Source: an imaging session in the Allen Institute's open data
# Inhibitory cells in visual cortex rebound after an image when the mouse holds still

An image appears for a quarter of a second and the screen returns to grey. In the visual cortex of this mouse, the response did not end there. The inhibitory cells dipped in activity together and then, about a third of a second after the image had gone, rose again with nothing new to see. About three quarters of them took part.

A late beat like this might be taken for a sign of a drowsy animal that has stopped paying attention. This mouse allowed a test, because it worked at its task, gave up, resumed and gave up again. The rebound was as large in the pauses of good performance as in long idleness. It vanished when the mouse moved, even by a small shift on the running wheel. A few cells, mostly near the cortical surface, became less active with movement, and on average they rebounded more than twice as strongly as the rest.

## The circuit and the experiment

Inhibitory neurons control when and how strongly the excitatory cells of the cortex fire. From other work, parvalbumin cells mainly inhibit cell bodies, somatostatin cells inhibit dendrites, and VIP cells inhibit other inhibitory cells. Layer 1, just under the surface, has its own types, including neurogliaform cells, which deliver slow inhibition. Here the calcium indicator jGCaMP8s was expressed in inhibitory cells in general, so the types were recorded side by side but cannot be told apart by label.

The recording, from the Allen Institute, covers 586 cells in the primary visual cortex of one 106-day-old female mouse. They lay in eight stacked planes, 400 µm wide and 36 to 306 µm deep, spanning roughly layers 1 to 3. Each plane was imaged about 11 times a second. Activity is given as ΔF/F, the change in fluorescence relative to a cell's baseline.

The mouse was in training on a change-detection task with eight natural images. One image was flashed repeatedly, for 250 ms every 750 ms, and licking when it changed earned water. The hour held 4,798 flashes, and none was omitted.

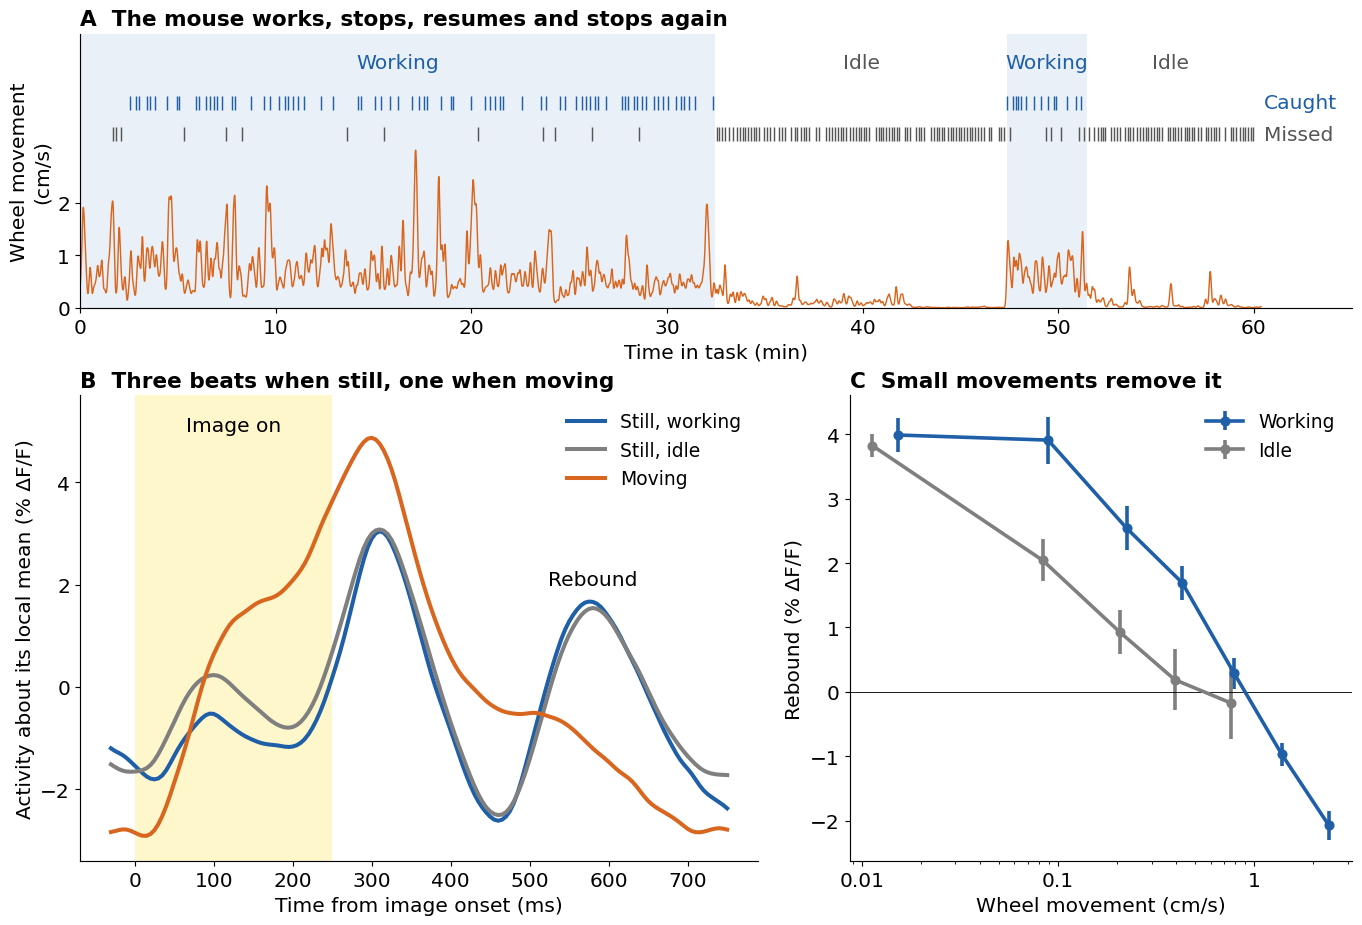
For the first 32 minutes the mouse caught 77 of 90 changes, with a median reaction time of 0.41 s. It then caught none of 89 in 15 minutes, 14 of 20 in a four-minute revival, and none of the last 53 (panel A). I call these periods working and idle. While working it also licked at about 16% of unchanged images. It never ran, but it often nudged the wheel. Below, "still" means no licking and wheel movement under 0.15 cm/s around a flash, and "moving" means more than 1 cm/s.

## The response to an image has three beats

In the still mouse, the population's average response to a repeated image peaked three times, at about 100, 310 and 580 ms after image onset (panel B above). That spacing corresponds to roughly four beats a second. The first beat followed the image's arrival. The second began while the image was still on and peaked just after it vanished. The third, the rebound, rose out of a deep trough at 460 ms.

Measured from trough to crest, the rebound averaged 3.7% ΔF/F over 2,047 flashes. It was reliable in 74% of cells, against under 1% when flash times were randomised. All eight images produced it, at 2.5 to 5.1% ΔF/F.

The average hides an intermittent, collective event. The rebound exceeded 5% ΔF/F after 40% of still flashes, against 17% for a rise at a random moment, and was absent after about a third. Shallow and deep cells agreed closely on which flashes had one (correlation 0.85), although they rose and fell together almost as closely at other moments. One rebound said almost nothing about the next (0.02), so the circuit seems to be triggered afresh each time.

The surrounding mesh of axons and dendrites, the neuropil, rebounded too, but its stray light does not explain the cells' signal. With that light subtracted in full, 59% of cells still showed the rebound. Brain motion is an unlikely cause, since the effect was largest when the animal was most still and had the same sign in most cells.

Other work describes a 3–5 Hz rhythm in mouse visual cortex that visual stimuli can evoke (Einstein and colleagues, 2017) and that involves the loop between thalamus and cortex (Nestvogel and McCormick, 2022). The rebound may be one cycle of that rhythm. In that case the trough would be a shared loss of excitation and the rebound its return, perhaps as thalamic cells recover from inhibition and fire together. However, the spacing of the beats also matches the length of the image, and activity not locked to the flashes had no clear 4 Hz peak. Neither the thalamus nor excitatory cells were recorded here, so the link is an inference from timing.

## Stillness permits the rebound, whether or not the mouse is working

During still moments the rebound was 4.0% ΔF/F when the mouse was working and 3.5% when it was idle, a difference within the noise. The same cells carried it in both conditions (correlation across cells 0.88). What differed was how often the mouse was still: for 26% of flashes while working and 82% while idle.

Movement changed the response altogether. Mean activity rose from 12 to 29% ΔF/F, and the three beats merged into one broad hump with a faint shoulder. Over the interval where the rebound had been, activity now fell by 1.3% ΔF/F, and only 5% of cells still rebounded. The loss was graded with the amount of movement (panel C above). The rebound withstood the slightest movements better during work than during idleness, at 3.0 against 1.3% ΔF/F. The loss also occurred during movement without licking, and when still and moving flashes were matched for the preceding level of activity.

The switch was fast. Around 198 licks made to unchanged images, the rebound was 4.0% ΔF/F on the flash before the lick, 0.4% on the flash that drew it, and absent on the next. One flash later it was back to 2.4%.

Nor did a rebound leave the mouse unable to see what came next. While working, it caught 32 of 35 changes that directly followed a large rebound, and 59 of the other 75. These numbers are too small to show a benefit, but they give no hint of a cost.

Movement was not the only influence. In still moments of the first working period, the rebound doubled from 2.3% ΔF/F in the first ten minutes to 4.8% afterwards. Early alertness may have been fading. Growing familiarity is another candidate, since familiar stimuli are known to evoke 5 Hz oscillations in this area (Gao, Lim and Chubykin, 2021). One session cannot separate the two.

The likely switch is the brief arousal that accompanies movement, through acetylcholine, noradrenaline or motor-related input, which would hold thalamus and cortex in steady firing. Pupil size was not available, so movement and its arousal cannot be separated. Either way, this circuit can enter and leave its resting mode within a second or two while the animal performs well.

## The rebound is timed from the image's end and appears last at the surface

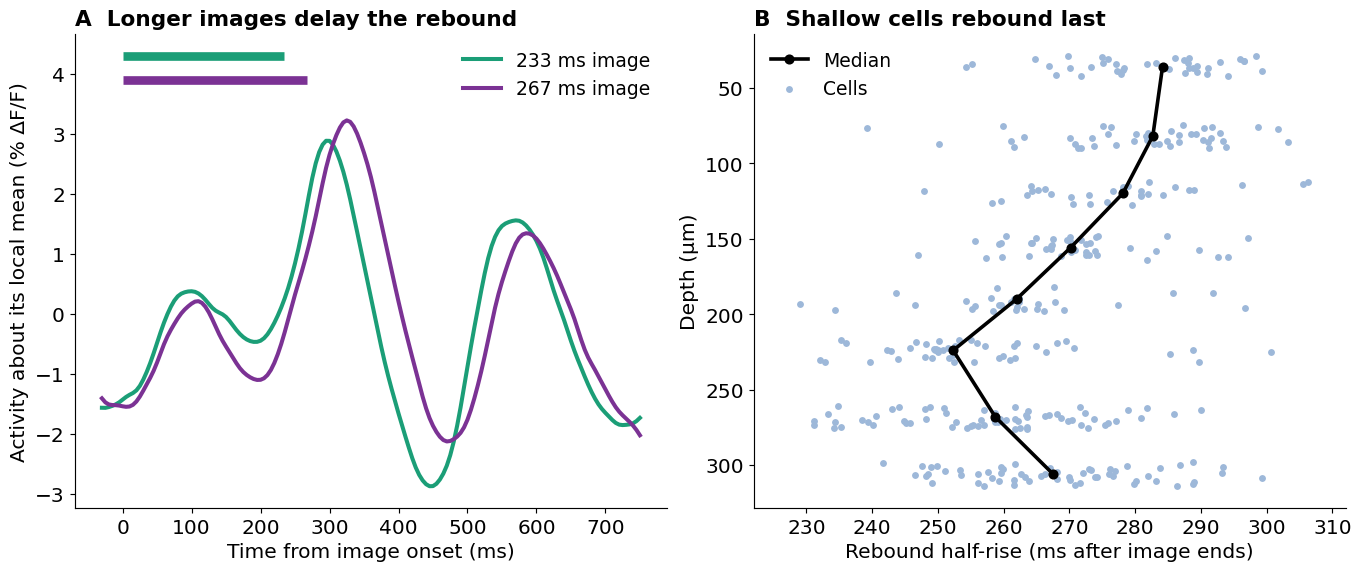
The rebound could be a delayed response to the image's arrival, a response to its disappearance, or an anticipation of the next flash. A small irregularity in the display helps to decide. Some flashes lasted one screen frame less than intended and others one frame more, making a 33 ms difference.

The longer images delayed the rebound's rise by 27 ms (95% interval 20 to 34 ms; panel A). They tended to follow shorter grey gaps, but the delay was still 22 ms when the gaps were equal. The first beat shifted by only 7 ms, which was indistinguishable from zero. The rebound is therefore timed mainly from the image's disappearance, as expected if that event starts or resets a cycle of suppression and recovery. This argues against a timer started by image onset. Because the next flash always arrived soon afterwards, the recording cannot show whether more cycles would have followed.

Cells joined the rebound in a consistent order. Among the 352 with the clearest rebounds, the median cell reached half height 268 ms after the image ended, and the middle 80% did so between 248 and 290 ms. Such fine timing is measurable because the flashes fell at different moments of the imaging cycle. Each cell's timing repeated in separate halves of the data (correlation 0.80).

Cells at 224 µm led, at 252 ms. The delay grew steadily towards the surface, reaching 284 ms in layer 1 (panel B). It is not a product of scanning order, because planes imaged at the same instant differed by up to 26 ms, the shallower one always later.

This fits excitation that arrives in the lower part of layer 2/3 and spreads upwards. Two observations complicate that reading. The deepest cells, at 306 µm, were not the earliest (268 ms). Shallow cells also tended to lag, less consistently and by up to about 20 ms, in their response to image changes. Part of the gradient may therefore reflect slower firing or slower calcium signals in superficial cell types.

## Shallow and deep cells respond differently

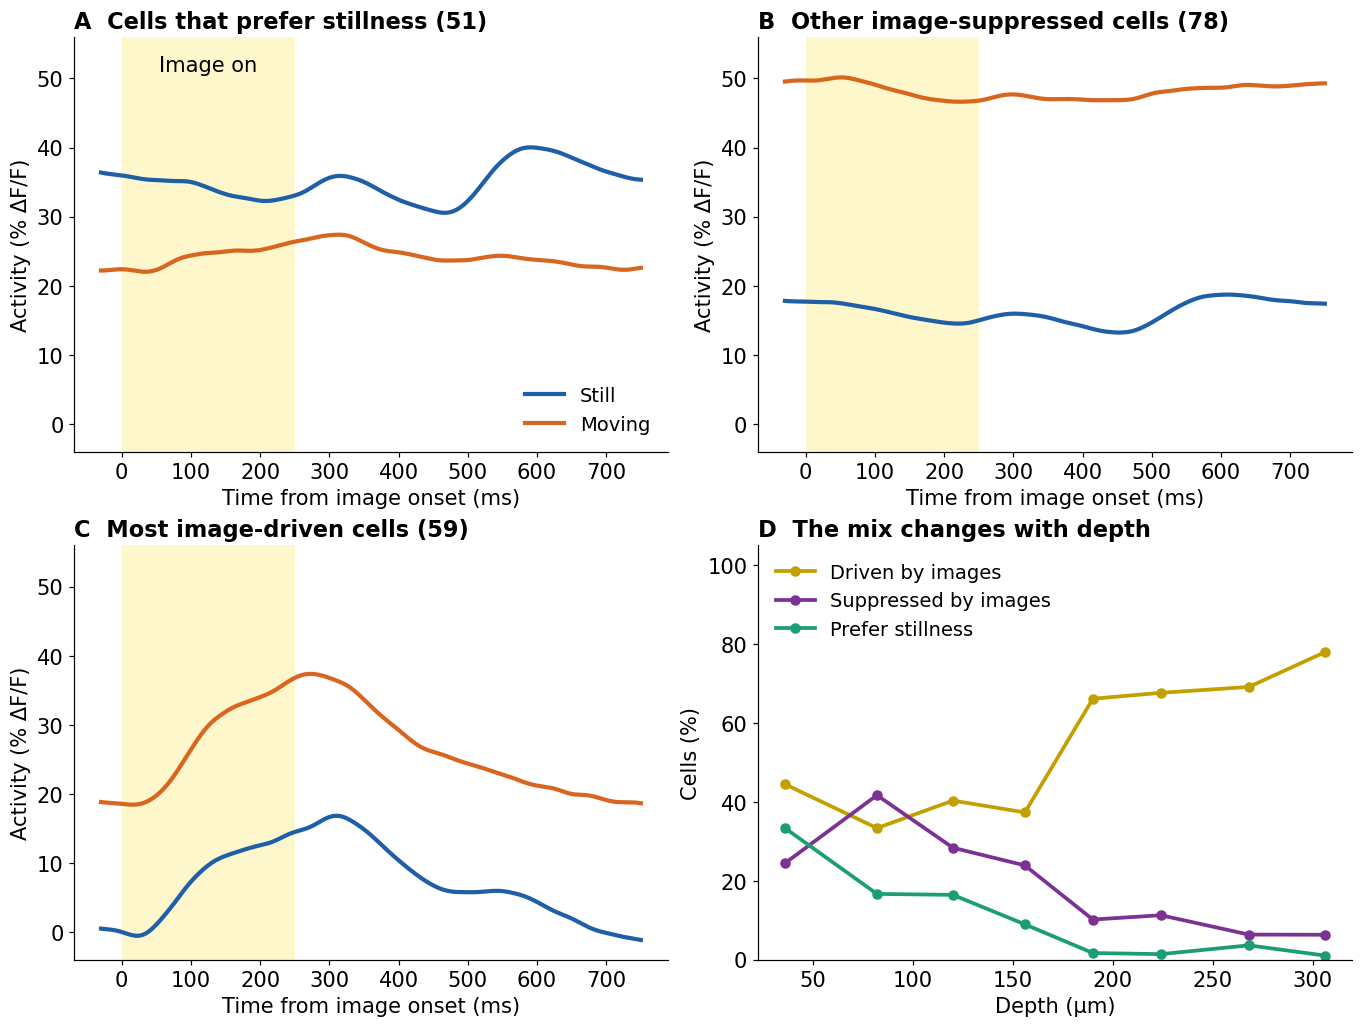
Movement raised activity in 89% of cells. A group of 51 cells, 9% of the total, did the opposite in both halves of the data, falling on average from 35 to 24% ΔF/F (panel A). They made up a third of the cells in the shallowest plane and only 2% of those at 190 µm or deeper.

These cells had large rebounds: 7.9% ΔF/F against 3.1% in the rest, measured in idle periods that played no part in picking them out. They supplied a third of the most strongly rebounding tenth of the population. In the still mouse, the rebound was the highest point of their whole flash cycle, and they were more active in the grey gap than during the image. In 30 of the 51, the drop with movement was visible even before stray neuropil light was removed. The group is thus unlikely to be an artefact of that correction, although its exact size depends on it.

Over the whole hour, repeated images drove 57% of all cells and suppressed 18%, relative to the moment before the flash. The balance shifted sharply between 156 and 190 µm (panel D). Above that level, 38% of cells were driven and 30% suppressed. Below it, 71% were driven and 8% suppressed. With neuropil light subtracted in full, the driven share fell to 37% overall, but the contrast between depths remained.

The balance also depended on movement. Images drove 73% of cells in the moving mouse but only 22% in the still one, where they suppressed 38%. Much of that apparent suppression is probably the previous rebound dying away, since only about 20 cells were reliably suppressed during movement.

Cells suppressed over the whole hour were of at least two kinds. Of the 103, 25 belonged to the stillness-preferring group. The other 78 nearly tripled their activity with movement, from 16 to 48% ΔF/F (panel B). At the opposite extreme, the most strongly image-driven tenth of the population lay mostly deep and showed only a shoulder where other cells rebounded (panel C).

Cell identities are guesses here. The suppressed, movement-loving cells resemble VIP cells, which familiar images suppress in this task (Garrett and colleagues, 2020). The deep, image-driven cells could be parvalbumin or somatostatin cells. The stillness-preferring cells are the surprise, because the main inhibitory classes of layer 1 are on average more active during running. However, Bugeon and colleagues (2022) found that a neurogliaform subtype and a layer 1 type of VIP cell are most active in resting, oscillating states. They also found that subtypes favouring rest lock more tightly to the oscillation. Similarly, cells here that favoured stillness rebounded more in the top 100 µm (rank correlation 0.51), though not below 200 µm. If they are neurogliaform cells, they would deliver a pulse of slow inhibition to the upper dendrites of pyramidal cells shortly before the next image.

## Image changes register even when the mouse ignores them

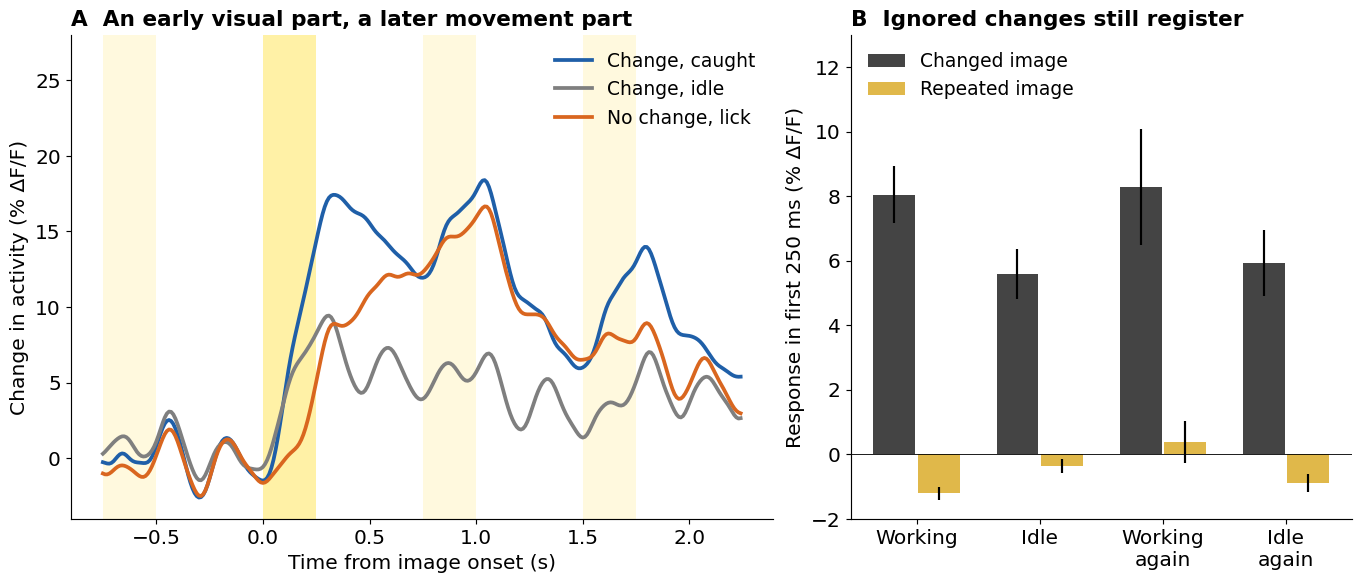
A changed image recruited the inhibitory population far more strongly than a repeat. Within the first 250 ms, on flashes without movement up to that point, 77% of cells responded more to a changed image than to the same image repeated, and none responded reliably less. With neuropil light subtracted in full, 54% still responded more.

This signal survived the mouse's loss of interest. The population distinguished changes from repeats on held-out flashes about equally well during work and idleness, scoring 0.93 and 0.91 on a scale where 0.5 is chance and 1 is perfect. The mouse ignored 142 changes while idle, although its visual cortex had the information. The simplest mechanism is adaptation: repetition weakens the inputs that one image uses, and a different image arrives through fresh ones.

The size of the response to a change did follow the task. Across the four periods it was 8.0, 5.6, 8.3 and 5.9% ΔF/F (panel B). Its recovery in the brief revival hints that bleaching or drift is not the cause, but that rise rests on 13 changes and is within the noise. The extra response during work could be attention, but it could also be preparation to move. Unchanged images that drew a lick evoked 2.5% ΔF/F more early activity than those that did not, about the size of the gap between work and idleness. Against that explanation, ten changes missed during work evoked a full-sized response.

Later activity largely followed action. A second after the flash, an unrewarded lick to an unchanged image had raised the population nearly as much as a rewarded detection (panel A). No stable pattern of background activity was found to mark working itself. The cell-by-cell differences between the first working and idle periods did not recur between the second pair (rank correlation −0.06).

## Cells share their fluctuations widely but keep their own image preferences

Despite their shared beats, 87% of cells distinguished among the eight images. The population identified the image on 99% of held-out repeats, and on at least 98% whether the mouse was moving, still or idle. Preferences were lopsided: two images were the favourites of 65% of selective cells, perhaps because of what those images placed in this patch of the visual field.

Neighbours were barely more alike than distant cells. For pairs in different planes, the correlation between image preferences was 0.23 at 20 to 50 µm of sideways separation and 0.19 beyond 300 µm. A cell compared with itself on separate trials gave 0.85.

Flash-to-flash fluctuations, with the effects of image and movement removed, also fell only slightly over that distance, from 0.24 to 0.20. Both slopes exceeded those obtained with shuffled positions. Depth mattered more than sideways distance. Nearby cells in adjacent planes correlated at 0.27, which fell to 0.25 with about 200 µm of sideways separation and to 0.20 with the same separation in depth. Subtracting neuropil light in full lowered these shared fluctuations by a third to a half but left the pattern intact. A plausible arrangement is a common drive broader than the imaged field, received differently by the cell types at each depth, on top of each cell's own sample of visual inputs.

## What remains open

One event is unexplained. Less than a second after the last image, with the wheel motionless, mean activity began to climb from 10 to 34% ΔF/F. It rose in 80% of cells and stayed high for the remaining 20 seconds or so. No such level was present before the task, but about a dozen bouts during it, mostly with movement, were as high. The end of an hour-long sequence may have aroused the mouse, but it happened once, and a change in the screen or apparatus cannot be excluded.

All of this comes from one hour in one mouse, and calcium signals report firing only indirectly. The firmest results are that the rebound is widespread, is timed from the image's end, and depends much more on stillness than on whether the animal is doing its task. Its thalamic origin and the identity of the superficial cells that express it so strongly are hypotheses, which thalamic recording and molecular labelling of these cells could test.

